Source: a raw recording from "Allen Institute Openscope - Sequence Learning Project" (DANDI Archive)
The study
Head-fixed mice on a running wheel passively watch three 2 s natural movie clips (A, B, C) while two-photon microscopy images four visual cortical areas at two depths each. It asks whether cortical neurons come to predict a learned sequence, and whether this is common to several areas.

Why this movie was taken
It is one of many recordings, not chosen for its content, and may be uneventful. Awake male mouse 686381 (Cux2-CreERT2;Camk2a-tTA;Ai93) had three A-B-C training sessions on record; here clips and grey screen come in random order, 67 min into the session. Posteromedial visual cortex (PM), 161 µm deep; GCaMP6f in upper-layer excitatory neurons brightens when a cell fires. Left: fluorescence, fixed contrast. Right: dF/F against each pixel's median in this clip, black 0% to white +48%; flickering speckle is noise. 142 frames, 0 to 59.33 s, about 0.42 s apart, each averaging four raw frames; 1.2 µm pixels. Stimuli change every 2 s (B at 0.8 s, A 2.8, grey 4.8, and so on). Recorded running is 0 until 30 s, mostly 30 to 42 s (3 s means up to 38 cm/s), then slight. Motion-corrected by the authors, smoothed; averaging hides fast events, and residual motion may remain.

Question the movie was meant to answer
Which cells, if any, change in brightness, when, and is there any relation to the stimuli or running?

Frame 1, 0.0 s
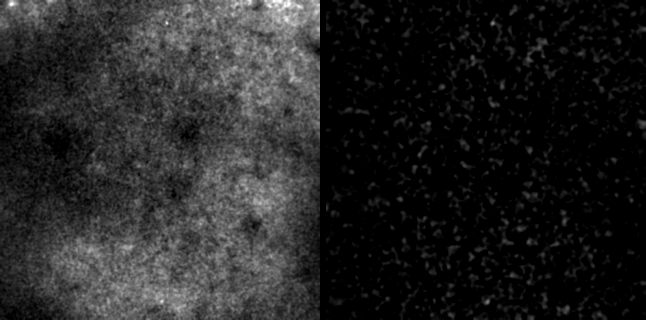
Upper-layer excitatory neurons of the posteromedial visual cortex make up this tissue, embedded in neuropil, the mesh of their dendrites and of axons, both local and arriving from other areas. When such a neuron fires, calcium enters through voltage-gated channels and binds GCaMP6f, which brightens within tens of milliseconds and fades over a few hundred. In other work, PM holds many neurons that running excites and many that it suppresses, with a slightly negative average (PMC8967903), and nearly all AM and PM neurons fire in particular segments of a natural movie (PMC10619982). The recording asks whether cells here follow clips A, B and C, now in random order after sequence training, or follow the running bout that starts near 30 s.

At this moment the population looks quiet, although clip C has been on screen for 1.2 s. The animal is still, and apart from a faint patch cut off by one border, the dF/F panel shows only speckle without the shape of a cell body. Baseline GCaMP signal is diffuse and few somata can be outlined, which suggests that neuropil and weakly labelled, silent cells supply most of it. The dark patches are probably blood vessels, which carry no indicator, or the shadows of vessels nearer the surface. Sparse spikes could still be hidden by noise and averaging, so quiet here means no clear calcium rise.

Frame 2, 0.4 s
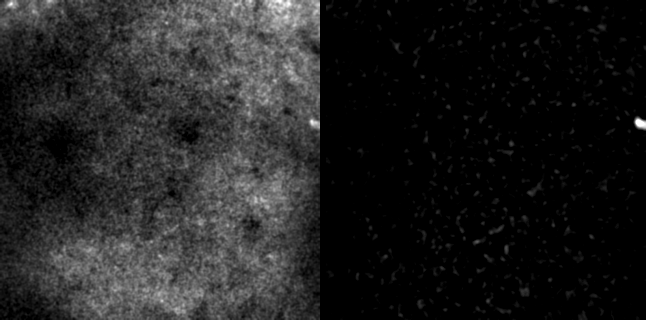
One neuron at the edge of the field has probably just fired, most likely a short burst, while its neighbours stay silent. A compact patch, about the size of a cell body and cut off by the border, grows from a faint trace at 0.0 s to the top of the dF/F range and also stands out in raw fluorescence, as expected when calcium fills a soma and binds GCaMP6f.

The response comes before clip B begins at 0.8 s and while the animal is still, so neither B's onset nor running triggered it. Clip C has been playing for about 1.6 s, so late images of C are a candidate, as is spontaneous activity. Motion bringing a bright structure in from beyond the border is unlikely, because the tissue pattern shifts sideways by well under a micrometre. A decay over the next frames would support a calcium transient.

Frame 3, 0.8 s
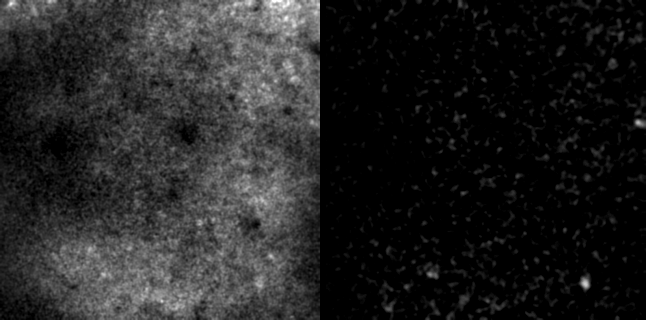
The edge neuron is now clearing its calcium while a second neuron, far from it in the same plane, has begun to respond. The edge patch falls from the top of the dF/F range to an intermediate level in one frame without shifting. That fade over roughly 0.4 s suits GCaMP6f after a short burst, as pumps and exchangers remove calcium, and it strengthens the reading of a transient over tissue motion.

The new patch is compact, about soma-sized and dark at 0.4 s, so this neuron probably fired one or a few spikes. A fainter patch to one side of it also rises above the noise, so a third cell probably fired weakly in the same frame. These two peak as the edge neuron fades, which suggests small numbers of cells firing in turn and no event shared across the population.

Clip C ends and clip B starts about now. Cortical responses lag by tens of milliseconds and this frame averages about 0.4 s, so the two new responses could belong to C's last images or to B's onset. The animal is still, so running is not the cause.

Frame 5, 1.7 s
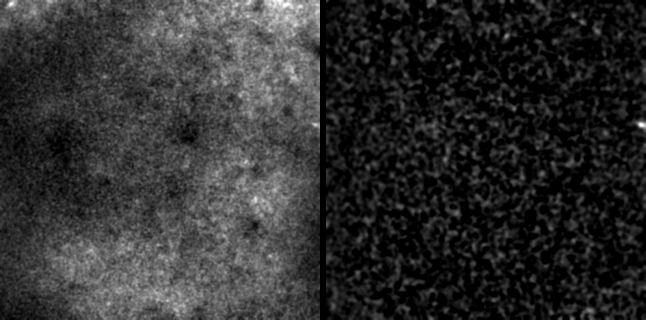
A third neuron has fired and recovered within this interval, and the cell that lit up at 0.8 s has already gone quiet. The new one appears at 1.3 s, about half a second into clip B, as a bright, slightly elongated patch, faintly visible in raw fluorescence too, and is lost in the speckle by 1.7 s. That brevity suits one or a few spikes followed by rapid calcium clearance. One response cannot show that B drove it.

The edge patch is weaker and narrower at 1.3 s, then brightens again by 1.7 s. This neuron has probably fired again, because the tissue pattern stays registered to well under a micrometre and a structure sliding in across the border is therefore unlikely.

Faint speckle rises across nearly the whole field from 1.3 s. It is probably not neuropil activity: dim tissue and bright tissue gain about the same absolute amount, whereas a calcium signal should be larger where there is more indicator. Stray light from the screen during B fits better. Running remains zero.

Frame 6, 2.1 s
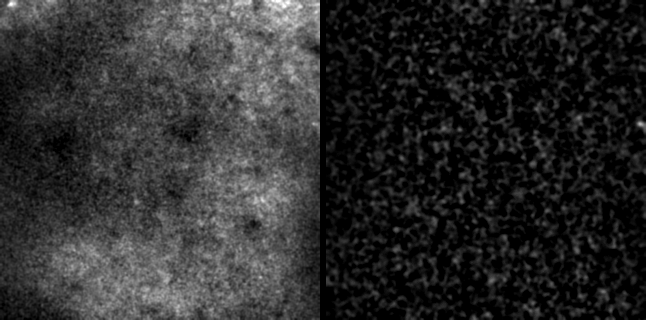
The edge neuron is probably clearing calcium again, and no other cell has clearly taken over. Its patch loses nearly half its signal in one frame at the same border position, a slower fade than between 0.4 and 0.8 s. Two rises each followed by a fall suit a cell firing separate short bursts, with GCaMP6f releasing calcium as pumps lower it. The tissue still shows no sideways shift large enough to carry a soma across the border, so motion remains the weaker explanation.

Elsewhere the neurons show no detectable response about 1.3 s into clip B. The cells active at 0.8 and 1.3 s have not returned, and a thin arc near a dark vessel region stays at noise level and is not soma-shaped. Only one cell away from the border has answered B so far in this plane, although weak or single-spike responses could be missed. The animal remains still.

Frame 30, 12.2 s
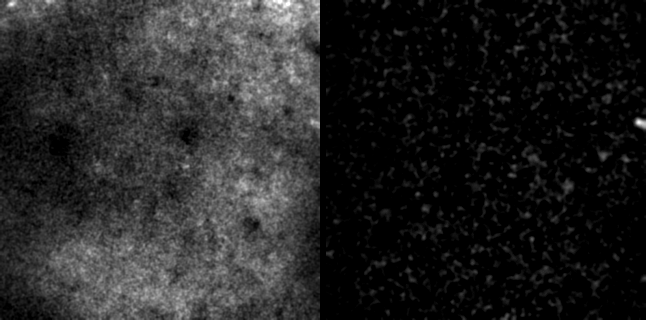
Different neurons are now answering different clips, each at its own delay. The clearest is a cell toward the lower right: it fires strongly from 3.4 to 4.2 s, starting about 0.6 s into clip A, and again from 7.6 to 8.4 s at nearly the same delay into the next A, with little signal between. Each response lasts over a second, which means continued spiking during a segment of the clip. A larger group joins on the second A only: four somata, two of them very bright, light together at 7.2 s and mostly fade within a frame.

The neuron that fired half a second into B at 1.3 s fires again at 9.3 s, half a second into the second B. Two fainter cells rise together at 10.9 s as clip C begins and are fading by 11.4 s. The edge neuron is silent from 10.1 to 11.8 s and brightens at 12.2 s, about 1.4 s into C; its burst at 0.4 s came about 1.6 s into the previous C. It also rose weakly at 6.3 s on grey, so the match is not perfect.

The field dims at 12.2 s by similar amounts in dim and bright tissue, as expected if less screen light leaks in, so the dimming does not show a depth shift. The animal has not run, so these responses are probably visual. Two repeats of A and B are still few.

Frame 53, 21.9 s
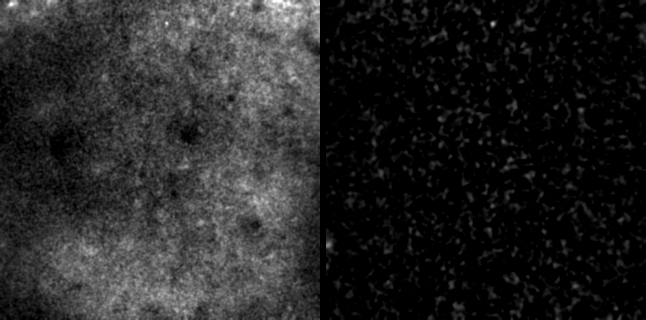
Clip C recruits cells late as well as early, and the order of firing follows the clip. During C at 14.8 s one neuron in the upper right is bright at 15.1 s; a neuron near the left border then rises from 15.6 s and peaks strongly at 16.0 s, about 1.2 s into the clip; and the edge neuron peaks at 16.4 s. As C gives way to grey at 16.8 s, the cell that lit up at the previous change from C to B, at 0.8 s, fires hard for one frame, so C's end explains both events better than B's start does. A lower-left neuron follows at 17.3 s, with grey on screen. Earlier, the cell that answered B at 1.3 and 9.3 s fired a third time at 13.0 to 13.5 s, soon after B began at 12.8 s.

The next C, at 20.8 s, is nearly empty so far. A soma-sized patch in the lower left appears at 20.6 s and is gone by 21.5 s, the edge neuron returns weakly at 21.0 s, and the left-border cell does not respond. Reliability is therefore incomplete.

A point near the top edge, about half the width of a soma, stays visible from 21.0 to 21.9 s. It could be a dendrite or bouton with sustained activity, or a fluorescent particle. The animal has stayed still, so running did not produce this sequence.

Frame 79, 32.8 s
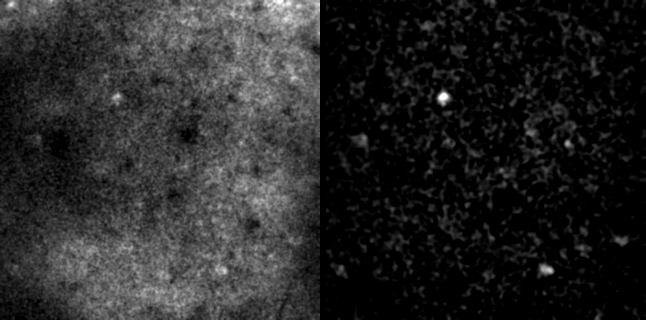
Many more upper-layer neurons are active now that the animal is running, and the screen is grey, so the increase is unlikely to be a response to clip content. Few cells stand out at 30.7 s, but by 32.0 s seven separate soma-sized patches are bright, several also in raw fluorescence. Each keeps its own time course: a central cell is active from 31.1 to 32.0 s and then disappears, one near the lower edge stays up from 32.0 to 32.8 s, and another brightens between 32.4 and 32.8 s just below a fading neighbour. The earlier grey screens brought far fewer cells, which favours arousal-linked neuromodulation raising excitability. In other work many PM cells are excited by running although the average is slightly negative (PMC8967903).

Running also moves the brain, but fixed structure outside the active cells looks almost as it did at rest and sideways shifts stay below half a micrometre, so motion or refocusing alone is a poor explanation for the group.

Before the run, stimulus-related firing continued at rest. The left-border and edge neurons both fired at 26.1 s, late in clip C, as they had on the C at 14.8 s. A new cell fired strongly at 27.4 s, early in B, and the repeating B cell returned at 29.0 to 29.5 s, soon after B restarted at 28.8 s.

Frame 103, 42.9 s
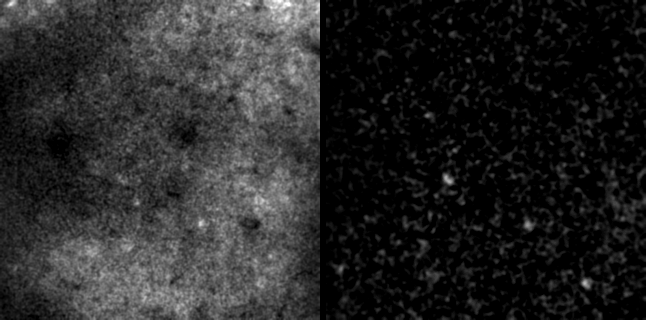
Running keeps the population unusually active, then activity returns near its resting level as the run slows. From 33 to 40 s three to seven cells are bright in most frames, against about one at rest, and the members keep changing. Grey, B, C and A clips shown in this bout each recruit more cells than the same stimulus did at rest, so the state adds to visual drive.

Clip timing still orders the firing. During C at 36.8 s, a cell in the upper field near its midline peaks at 37.4 s, the left-border neuron at 37.9 s and the edge neuron at 38.3 s; then the cell that marked earlier C endings fires at 38.7 s, its strongest response yet, although A now follows. The lower-right cell that answered both earlier A clips fires from 39.6 to 40.4 s, its third A in three, while another neuron, silent at rest except for weak signals, peaks strongly at 39.1 s.

During C at 40.8 s the repeating B cell fires from 40.8 to 41.2 s, so its preference is not exclusive. The upper midline cell responds moderately at 41.2 s, and the left-border neuron peaks at 42.1 s and fades in place by 42.5 s. Weaker cells appear at 42.9 s as C ends, including the C-end cell and the central cell active on grey near 32 s. The speckle rise at 41.2 to 41.7 s matches earlier clips and is probably screen light.

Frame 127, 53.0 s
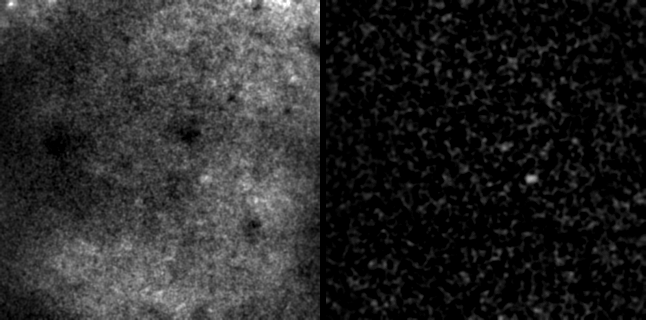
Running has nearly stopped, and small stimulus-linked groups fire from a quiet background. The central cell seen on grey near 32 s brightens again at 43.3 s, about half a second after clip C gave way to grey, and fires more strongly at 49.2 s, at the same delay after the next change from C to grey. At both changes the C-end cell fires first, at 42.9 and 48.8 s, as expected if it responds to the clip's last images and the central cell to the grey screen or to loss of the clip.

During C at 46.8 s, the upper midline cell rises from 46.7 s, is strong at 47.1 s and fades by 48 s, joined by a neuron right of centre at 46.7 to 47.1 s and one at the lower-right border. The left-border and edge neurons, active late in the two previous C clips, stay silent here, so these cells vary together from one presentation to the next.

At the end, the neuron right of centre that fired at 46.7 s fires again: absent at 52.2 s, faint at 52.6 s, stronger in place at 53.0 s. It starts in the last part of B or at the grey onset at 52.8 s. The speckle rise at 51.3 s has the time course of earlier B clips and equal size in dim and bright tissue, so screen light is the likely source.

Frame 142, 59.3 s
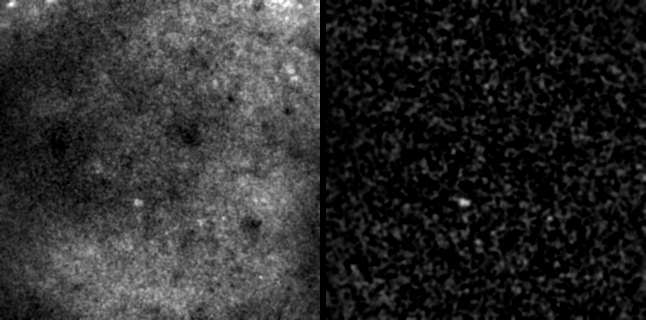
Clip C brings the last large response, and it comes with only slight running. From 55.1 to 56.8 s up to seven cells are bright together. The upper midline cell and a lower-right border cell lead from 55.1 s, the edge neuron starts with them but peaks at 56.4 s, the left-border neuron peaks at 56.0 s, and several weaker cells join. These are largely cells that answered earlier C clips, in much the same order, so the clip's content is the best explanation for the group; slight arousal may have strengthened it.

When C gives way to grey at 56.9 s, the central cell that marked earlier changes to grey brightens at 57.2 s and is gone by 57.6 s. Its neighbour, a little below and to one side, brightens at 58.9 s and is still up at 59.3 s. That stimulus change is from grey to grey, so nothing new appeared on screen and this firing is probably spontaneous. Both neighbours had also been dimly active near 53.9 s, during the previous grey. A tiny point near the lower right persists from 57.6 s onward, more like a process, bouton or particle than a soma.

Across this clip, firing is sparse but not random. Separate cells repeat with A, with B, with early, late or final parts of C, and with the return of grey, while the running bout recruits additional cells.

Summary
Firing neurons admit calcium, GCaMP6f binds it and brightens, and the signal fades as calcium is cleared. Here upper-layer PM neurons fire sparsely over a diffuse background, usually about one detectable cell per frame at rest, but much of that firing repeats with the stimulus. A lower-right cell fires from about 0.6 s into all three A clips. A cell right of centre fires early in five of eight B clips, and once in C. In C, cells fire in turn: an upper midline cell in the first half second, a left-border neuron near 1.2 s, the edge neuron near 1.5 s, and another cell as C ends. A central cell brightens after seven of nine changes from a clip to grey or from one grey to the next, mostly when a clip has just ended, though it also fires in two C clips. During the run, three to seven cells are bright in most frames from 33 to 40 s. A group of up to seven at 55 to 57 s is made largely of C-responsive cells.

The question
Yes: single cells change briefly, and both stimuli and running matter. About a quarter of roughly 80 active sites differ between A, B, C and grey at a level reached by about 3% of background spots. The upper midline cell shows why identity matters: its clear responses at 37, 41, 47 and 55 s, and a weak one at 11 s, all fall in C. Its burst near 35 s starts before or at the grey onset during fast running, so it is probably not a response to grey. It misses C at 20.8 and 24.8 s. The edge site is probably a neuron too: it rises 1.3 to 1.7 s into seven of nine C clips, with occasional firing elsewhere, and sideways tissue shift stays below half a micrometre.

Running adds to this. Every stimulus shown between 30.8 and 40.8 s recruits more cells than any matching presentation outside the bout: grey 12 and 12 against 1 to 6, B 15 against 0 to 7, C 11 against 2 to 9, A 10 against 3 and 7. Fixed structure changes little, so refocusing is a poor explanation. It is still a single bout, and in other work PM cells correlate with running in both directions, slightly negative on average (PMC8967903). Sequence prediction cannot be tested here: there are too few repeats and no untrained comparison.

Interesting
1. A lower-right cell fires as C ends at all nine endings, weakly at some, whether B, A or grey follows, and at none of the other 21 stimulus changes. It could respond to C's final images or to the clip's disappearance; it is not selective for what comes next. Most AM and PM neurons fire in particular movie segments (PMC10619982). High confidence in the timing, low in the cause. Test: truncate or extend C, and see whether the response follows the images or the offset.

2. C-responsive cells vary in reliability together. The left-border neuron and edge neuron both answer C at 14.8, 24.8, 36.8, 40.8 and 54.9 s and both fail at 20.8 and 46.8 s, while the upper midline cell responds at 46.8 s and is much stronger after running begins. Late-C cells were already strong at rest, so a general gain increase does not explain this. Eye position, pupil-linked state or shared input could. Moderate confidence. Test: relate each response to eye position and pupil size over many C repeats.

3. Speckle across the field rises and falls with a time course specific to each clip. It adds the same absolute amount to dim and bright tissue, and recurs in another area and another session of this mouse, so stray screen light is the likely source, and neuropil activity or motion unlikely. It inflates dF/F most in dim regions. High confidence that it is additive and clip-locked, moderate in the source. Test: play the clips with the laser shuttered.

